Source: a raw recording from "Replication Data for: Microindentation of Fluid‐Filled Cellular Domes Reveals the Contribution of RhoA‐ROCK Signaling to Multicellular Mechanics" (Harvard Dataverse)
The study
The authors indent fluid-filled domes, places where a cultured cell monolayer lifts off the dish, with a micro-tensiometer to probe how RhoA-ROCK signalling relates to multicellular mechanics. Cell type and species are not stated; a lab sheet suggests iPSC-derived choroid-plexus-like epithelium (inferred).

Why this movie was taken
It belongs to a permeability assay with 4 kDa dextran, in which nine fields were each recorded twice at '0hr' and twice at '2hr' of Rho activator (Rho Activator II inferred; dose unknown), with no untreated time-matched control. This is field 3, the last of its four recordings, begun 183 min after the first baseline began, with higher detector gain and, in some fields, changed focus. Live cells, top view, one confocal plane, 4x/0.2 NA, field 3.1 mm wide (3.04 µm/pixel, binned 2x2). Grey is 488 nm-excited fluorescence, inferred to be dextran; darker areas then have less dye in the optical section. No cell label is recorded, domes are not annotated and the bright specks are unidentified. 15 frames, 86 s apart, 0 to 1198 s. Dextran and drug addition times are not recorded; no stimulus is recorded during filming. Contrast is fixed within this movie, with the brightest specks clipped; brightness cannot be compared between movies.

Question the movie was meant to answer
Does the distribution of dextran fluorescence across the monolayer change over 20 min at nominally 2 h of Rho activator, and if so, where?

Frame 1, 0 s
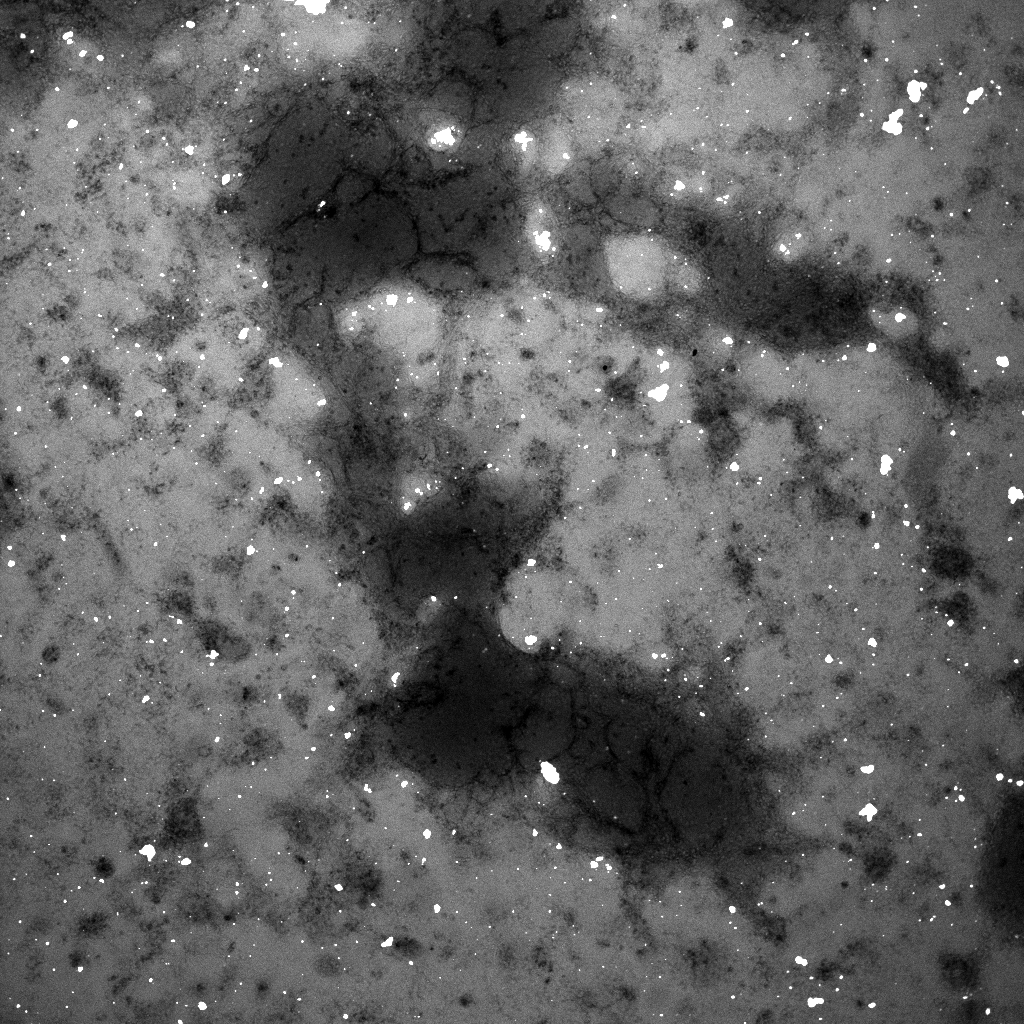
This is a living cultured cell sheet, probably a choroid-plexus-like epithelium, which seals its apical medium from the fluid beneath it. In dome-forming epithelia, ion transport draws water basally, and where the sheet detaches the trapped fluid lifts it into domes. Choroid plexus carries its Na+/K+-ATPase apically and secretes cerebrospinal fluid (PMC11048166), so its doming would imply altered or inverted transport. Tight junctions hold dome fluid in and slow 4 kDa dextran, which is small enough to seep between cells. RhoA, through ROCK, drives myosin II to tense the actin belt at these junctions; in gut epithelium this contraction raises junctional permeability (PMC7278945). The test is whether dextran redistributes over 20 min, late in Rho activation.

At the start the dye is already strongly uneven. Broad, connected territories up to about a millimetre long hold less dextran than their surroundings, as expected if raised tissue or sealed dome fluid displaces dye from the optical section; thick cell masses or a tilted focal plane could do the same. The same territories stand in this field's baseline recording nearly three hours earlier, so Rho activation did not create them. Fine dark lines branching within them are probably folds or cell ridges, since they span many cell widths. Rounded dye-rich pockets roughly 200 µm across adjoin these territories and may be medium-filled hollows or domes that dextran has entered. The dark areas are not empty of signal, but out-of-focus light through this low-NA lens could account for that, so leakage cannot be judged from one frame.

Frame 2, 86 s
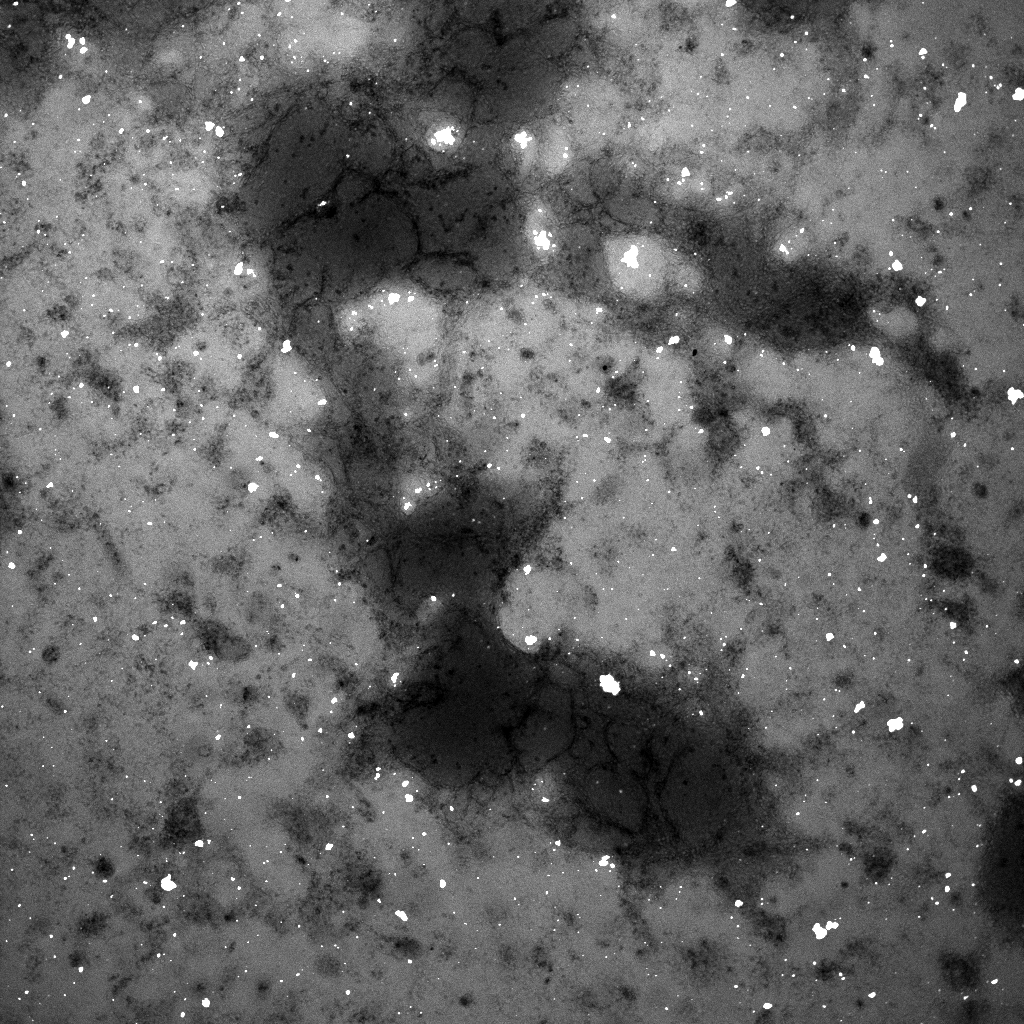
The sheet holds its shape and its dextran pattern over this first interval, while the fluid over it probably keeps moving. The dye-poor territories, their branching dark lines and the rounded pockets keep the same outlines. In free fluid, 4 kDa dextran should spread roughly 200 µm in 86 s, so sharp borders that persist suggest that tissue displaces the dye or a seal holds it out. They do not look like a gradient in open medium relaxing.

Many bright particles have changed position, including clumps tens of micrometres wide, too large to diffuse that far. They are probably loose in the medium and carried by convection, although 86 s gaps make individual matches uncertain. Others stay put beside the dark territories, so they are probably stuck or lodged there. A large clump now lies over one of the rounded dye-rich pockets; this slightly favours a hollow open to the medium over a sealed dome, unless the clump is merely passing above it in this thick optical section.

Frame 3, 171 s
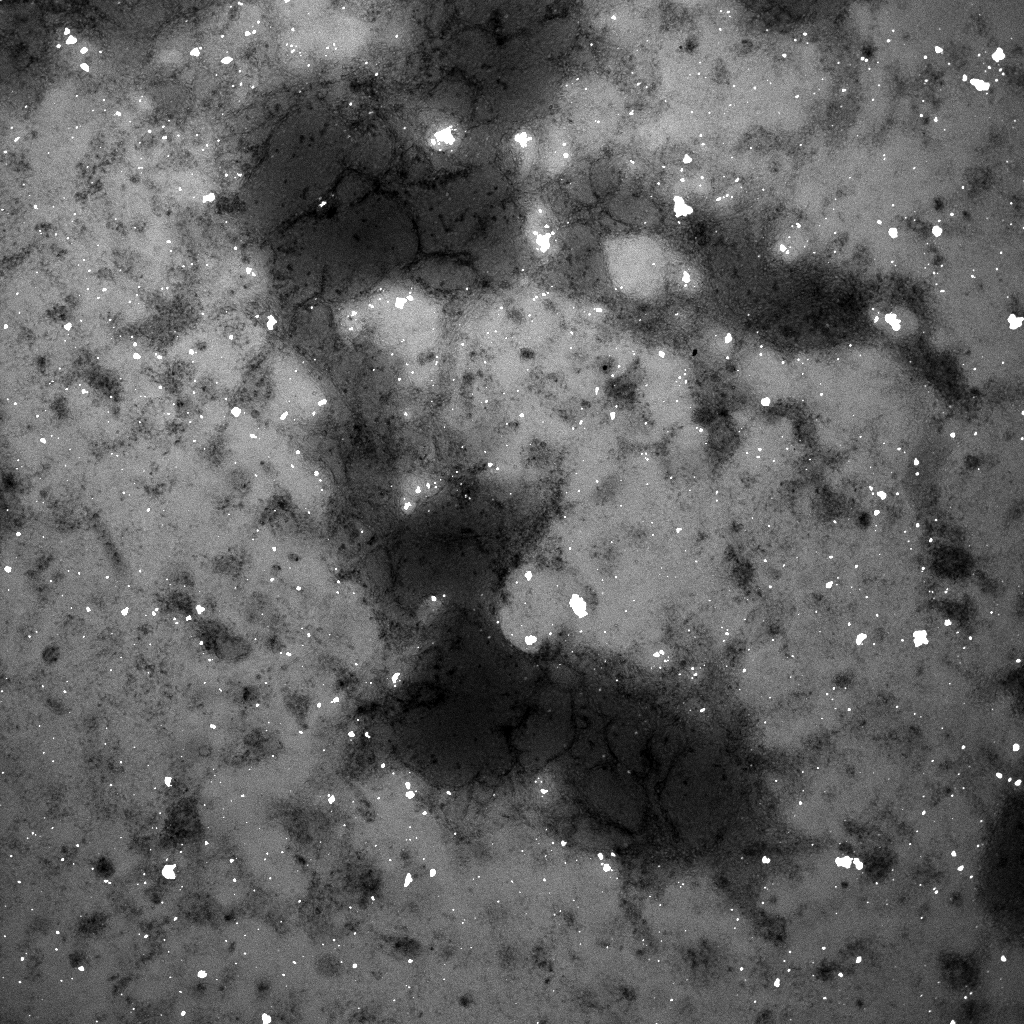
The sheet still holds its dextran pattern, while the medium above it probably carries loose material past. The large dye-poor territories, their dark ridges and the rounded pockets keep their outlines, so I see no sign of a dome collapsing or of dye breaking in.

Several large clumps can be matched tentatively, and on one side of the field they drift roughly the same way, by 200–270 µm, or about 3 µm/s. Clumps elsewhere moved less. This coherence supports convection, perhaps thermal, over diffusion. Such flow should also stir the dye in open medium, strengthening the case that fixed tissue shapes the dark territories.

The clump over the rounded pocket has left and another now overlies a different pocket, so my earlier inference of an open hollow loses its support: these clumps are probably passing above. One small round dark body also seems to have drifted about 90 µm the same way, possibly a floating, dye-excluding cell cluster; not every small dark spot need belong to the sheet.

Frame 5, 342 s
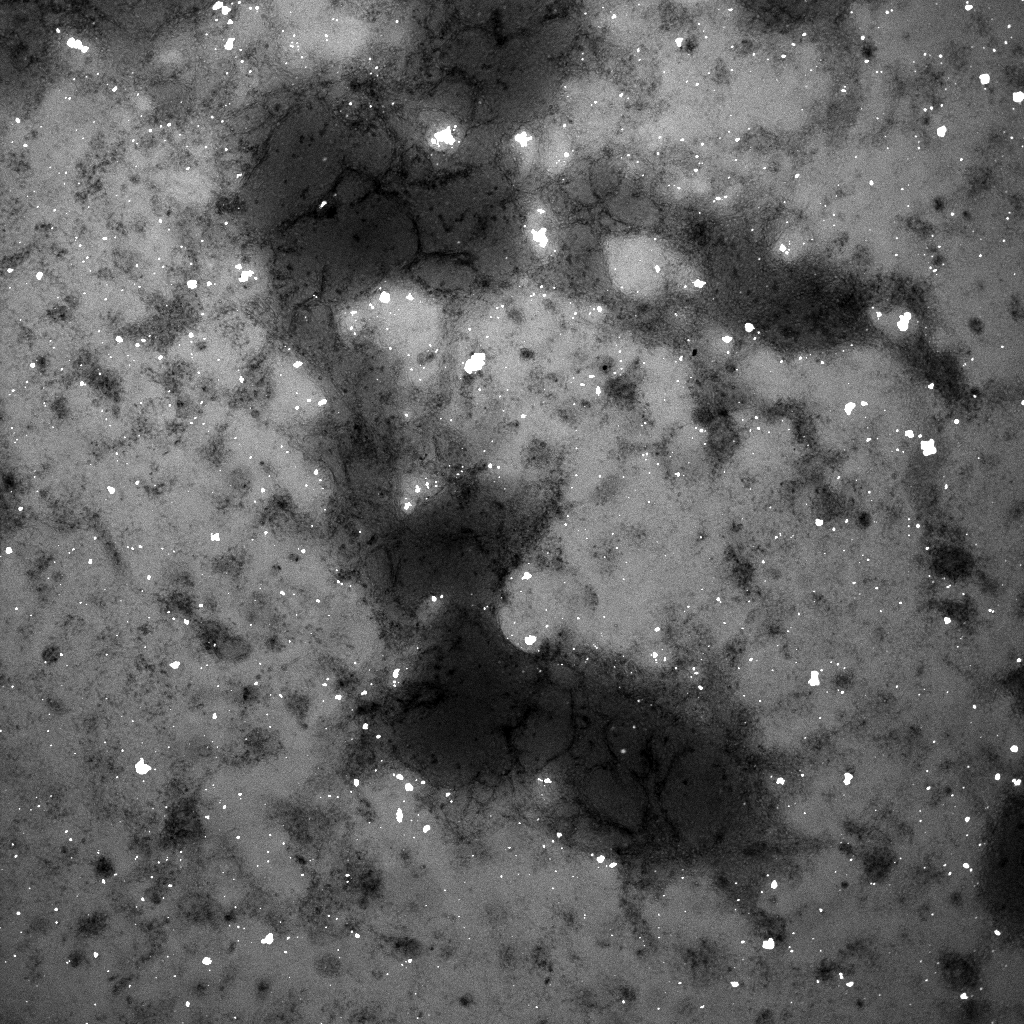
The sheet keeps its form, but one part of it may be starting to take up dextran. The left-hand compartment of the lower dye-poor territory, enclosed by dark ridges, is now about 5% brighter than at the start, while most other dye-poor compartments stay within about 1–2% once shared brightness changes are removed. A slow leak of dye into sealed fluid beneath the cells would do this; so would a slight sinking of the tissue that lets more medium into the optical section. Territories, ridges and pockets keep their borders, with no visible dome collapse.

The medium is clearly moving. One large clump leaves the pocket beside the central dark territory and travels about 0.8 mm, at roughly 5 then 4 µm/s, faster than my earlier estimate. The small round dark body moves about 400 µm the same way, nearly all in the first half, then almost stalls, so it was not fixed in the sheet. This is probably a floating, dye-excluding cell cluster. Local convection may have slackened, or the cluster may have snagged.

A clump inside a small dye-rich pocket seems to turn in place without leaving. It is probably caught in a recess, which modestly favours an open hollow there; adhesion to the cells could also hold it.

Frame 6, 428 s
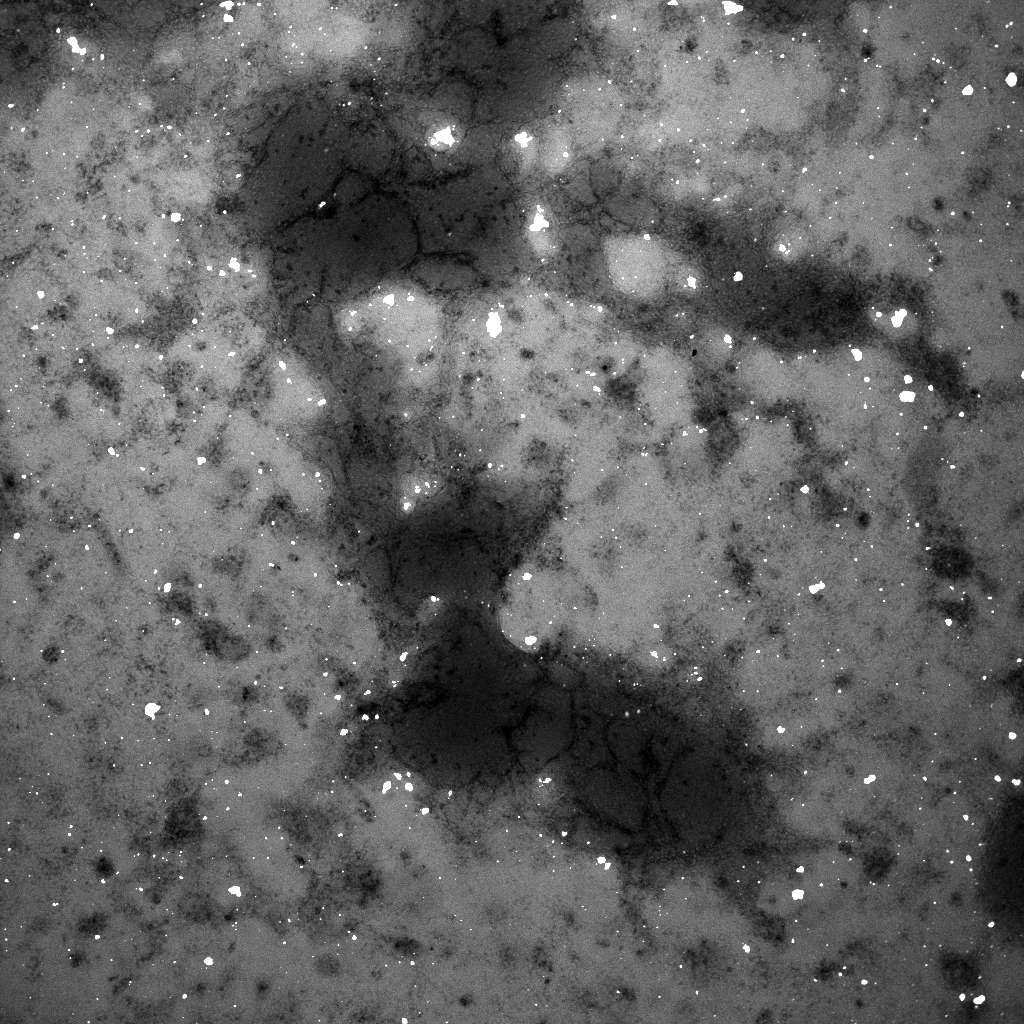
The sheet keeps its outlines, while the left-hand compartment of the lower dye-poor territory continues its slow rise to about 6% above its starting signal and most other compartments stay nearly flat. The medium above keeps flowing: most large free clumps I can match, on both sides of the field, drift broadly the same way by about 130–270 µm, or roughly 1.5–3 µm/s. Convection therefore seems to span the whole field.

One clump moves about 160 µm from the border onto the dye-poor territory beside the right-hand rounded pockets, keeping pace with its neighbours. Open medium probably extends over this territory, so its low signal reflects dye displaced or held out beneath the flow rather than a barrier reaching up through it.

The small round dark body moves again, by about 135 µm (1.6 µm/s), at a pace like that of nearby clumps. Its stall was therefore brief: it was not firmly stuck, and it still behaves like a cell cluster floating low in the medium. Clumps in at least two small dye-rich pockets shift or turn without leaving, which fits recesses sheltered from the current, or tethering to cells.

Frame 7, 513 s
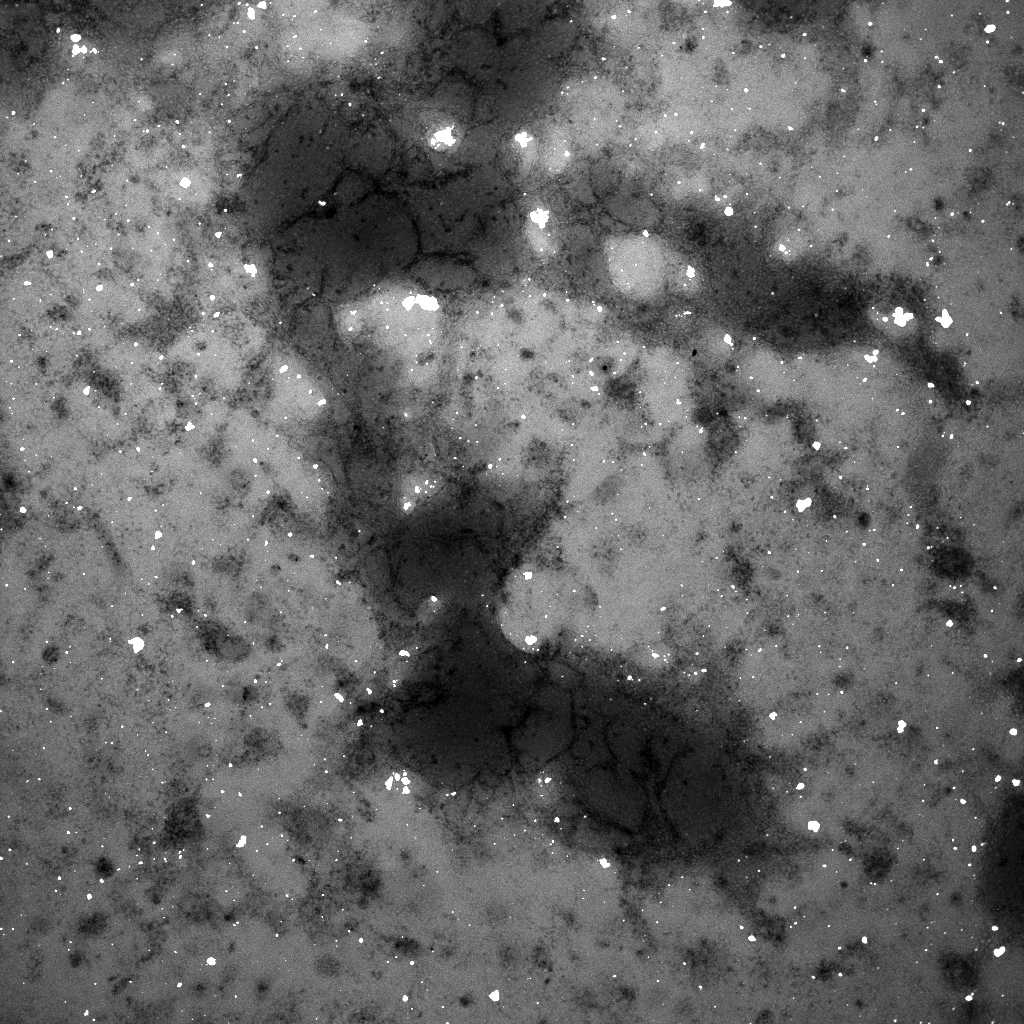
The sheet again keeps its borders, with no dome collapse. The left-hand compartment of the lower dye-poor territory brightens further, to about 8% above its start. The rise fades beyond the ridges that bound it, as expected if one compartment slowly fills with dye or settles while its neighbours hold.

The overlying medium still flows broadly as before. Several large clumps that I can match on both sides of the field drift about 150–250 µm in roughly the same direction, or 1.7–3 µm/s. The clump that had moved onto the right-hand dye-poor territory has probably crossed it, travelling about 200 µm to the far border. This strengthens the case for open medium over that territory, so tissue or sealed fluid below probably keeps the dye signal low.

Clumps in several small pockets remain in place or only change outline, as expected if sheltered or tethered. Near the pocket below the central dark territory, one large clump disappears as the material inside enlarges. It was probably captured there, since the enlarged mass matches the two combined, although an 86 s gap leaves that match uncertain. The small dark body drifts another 160 µm or so and reaches the edge of the field, so it is carried by the flow rather than attached to the sheet.

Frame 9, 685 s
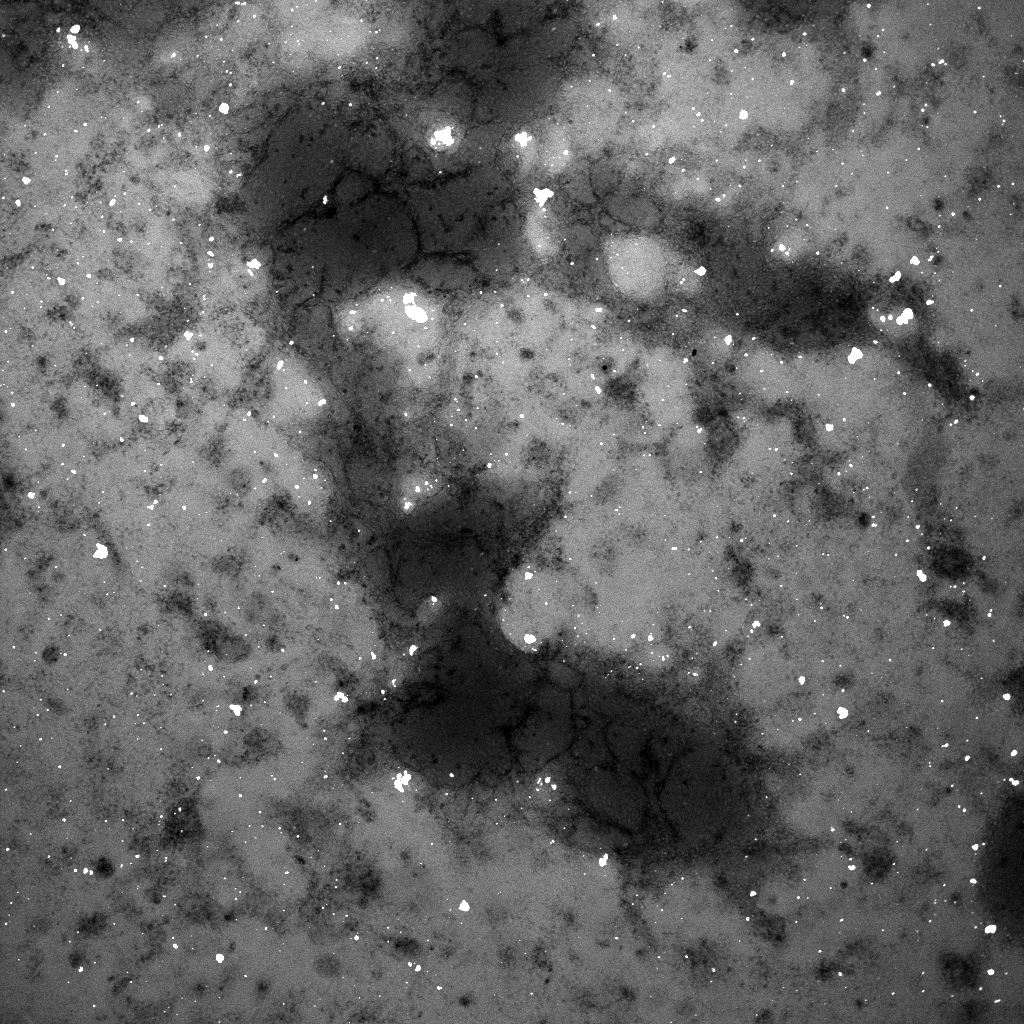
The sheet still keeps its borders, with no dome collapse, but more than halfway through its dextran signal is no longer quite as it began. The left-hand compartment of the lower dye-poor territory stands roughly a tenth above its starting signal. Its ridges have not moved or blurred, so a general focus drift is unlikely; slow dye entry or a small fall in tissue height remain possible.

The medium keeps moving, now unevenly. A clump approaching the right-hand dye-poor territory probably travels about 320 µm, then only 150 µm as it nears the border, and one far across the field drops from roughly 230 to 70 µm. Two clumps farther upstream keep or slightly raise their pace (about 130–155, then 150–195 µm). The whole flow has therefore not slackened. The slowing clumps may have sunk toward the cells, where drag against the surface slows the fluid, or brushed the tissue.

The large clump in the pocket below the central dark territory turns but stays, which fits possible capture there. Another creeps about 70 µm downstream along a narrow pocket, suggesting partial shelter or a loose hold on the cells rather than firm attachment.

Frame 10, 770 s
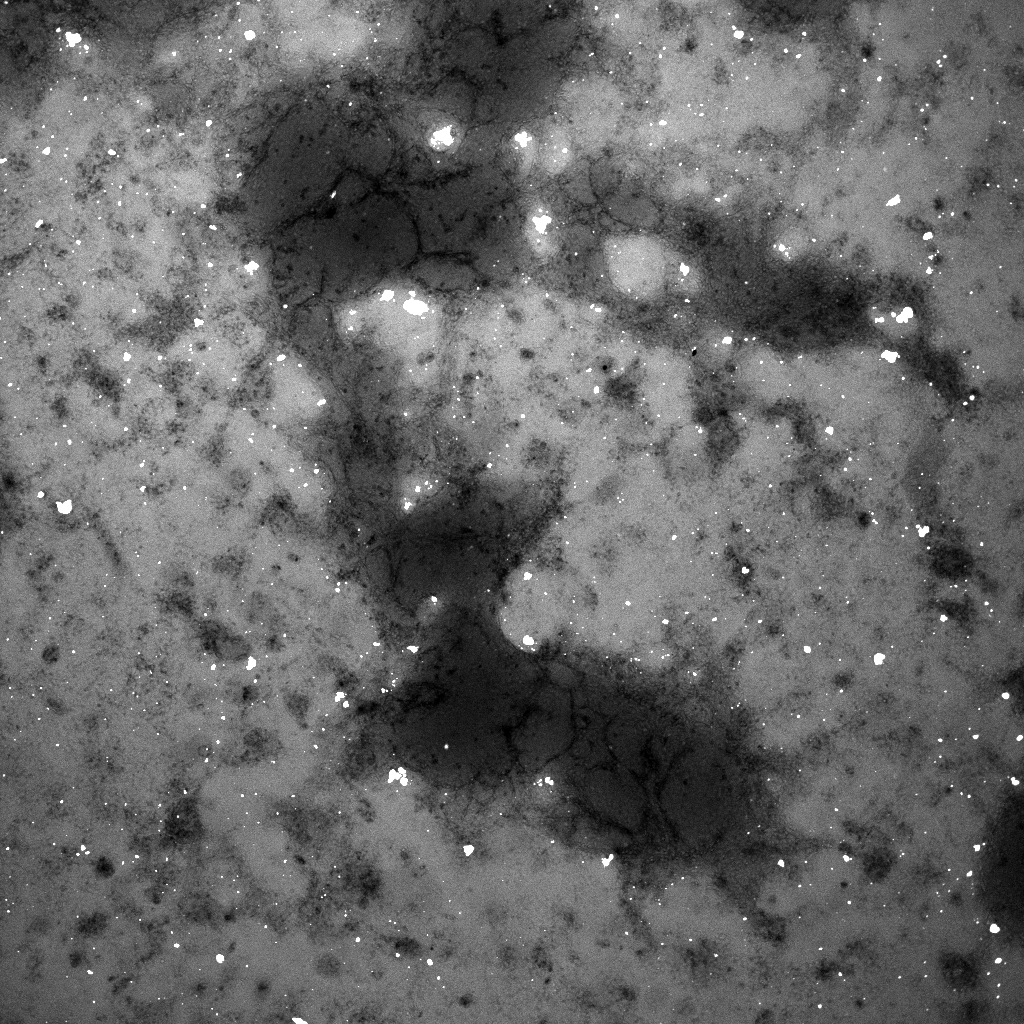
The left-hand compartment of the lower dye-poor territory keeps gaining signal, now about 11% above its start, while most of the other dye-poor compartments stay nearly steady. Territories, ridges and rounded pockets hold their borders, so if dye is leaking in, it does so without any visible collapse of a dome.

The overlying flow continues, with several free clumps probably moving 140–195 µm (about 1.7–2.3 µm/s). The clump that slowed at the right-hand dye-poor territory does not cross it; it slides about 105 µm along the border. Unlike the earlier clump that crossed, it probably travels low in the medium and is turned aside by raised tissue, or by fluid deflected around it. This favours real relief there, though one path is thin evidence.

The clump in the narrow pocket now moves about 80 µm back upstream, so my earlier downstream creep was not steady escape; a small eddy or a flexible tether could explain the reversal. In the pocket below the central dark territory, the captured material separates into two pieces, so it was probably loosely gathered rather than firmly bound to the cells.

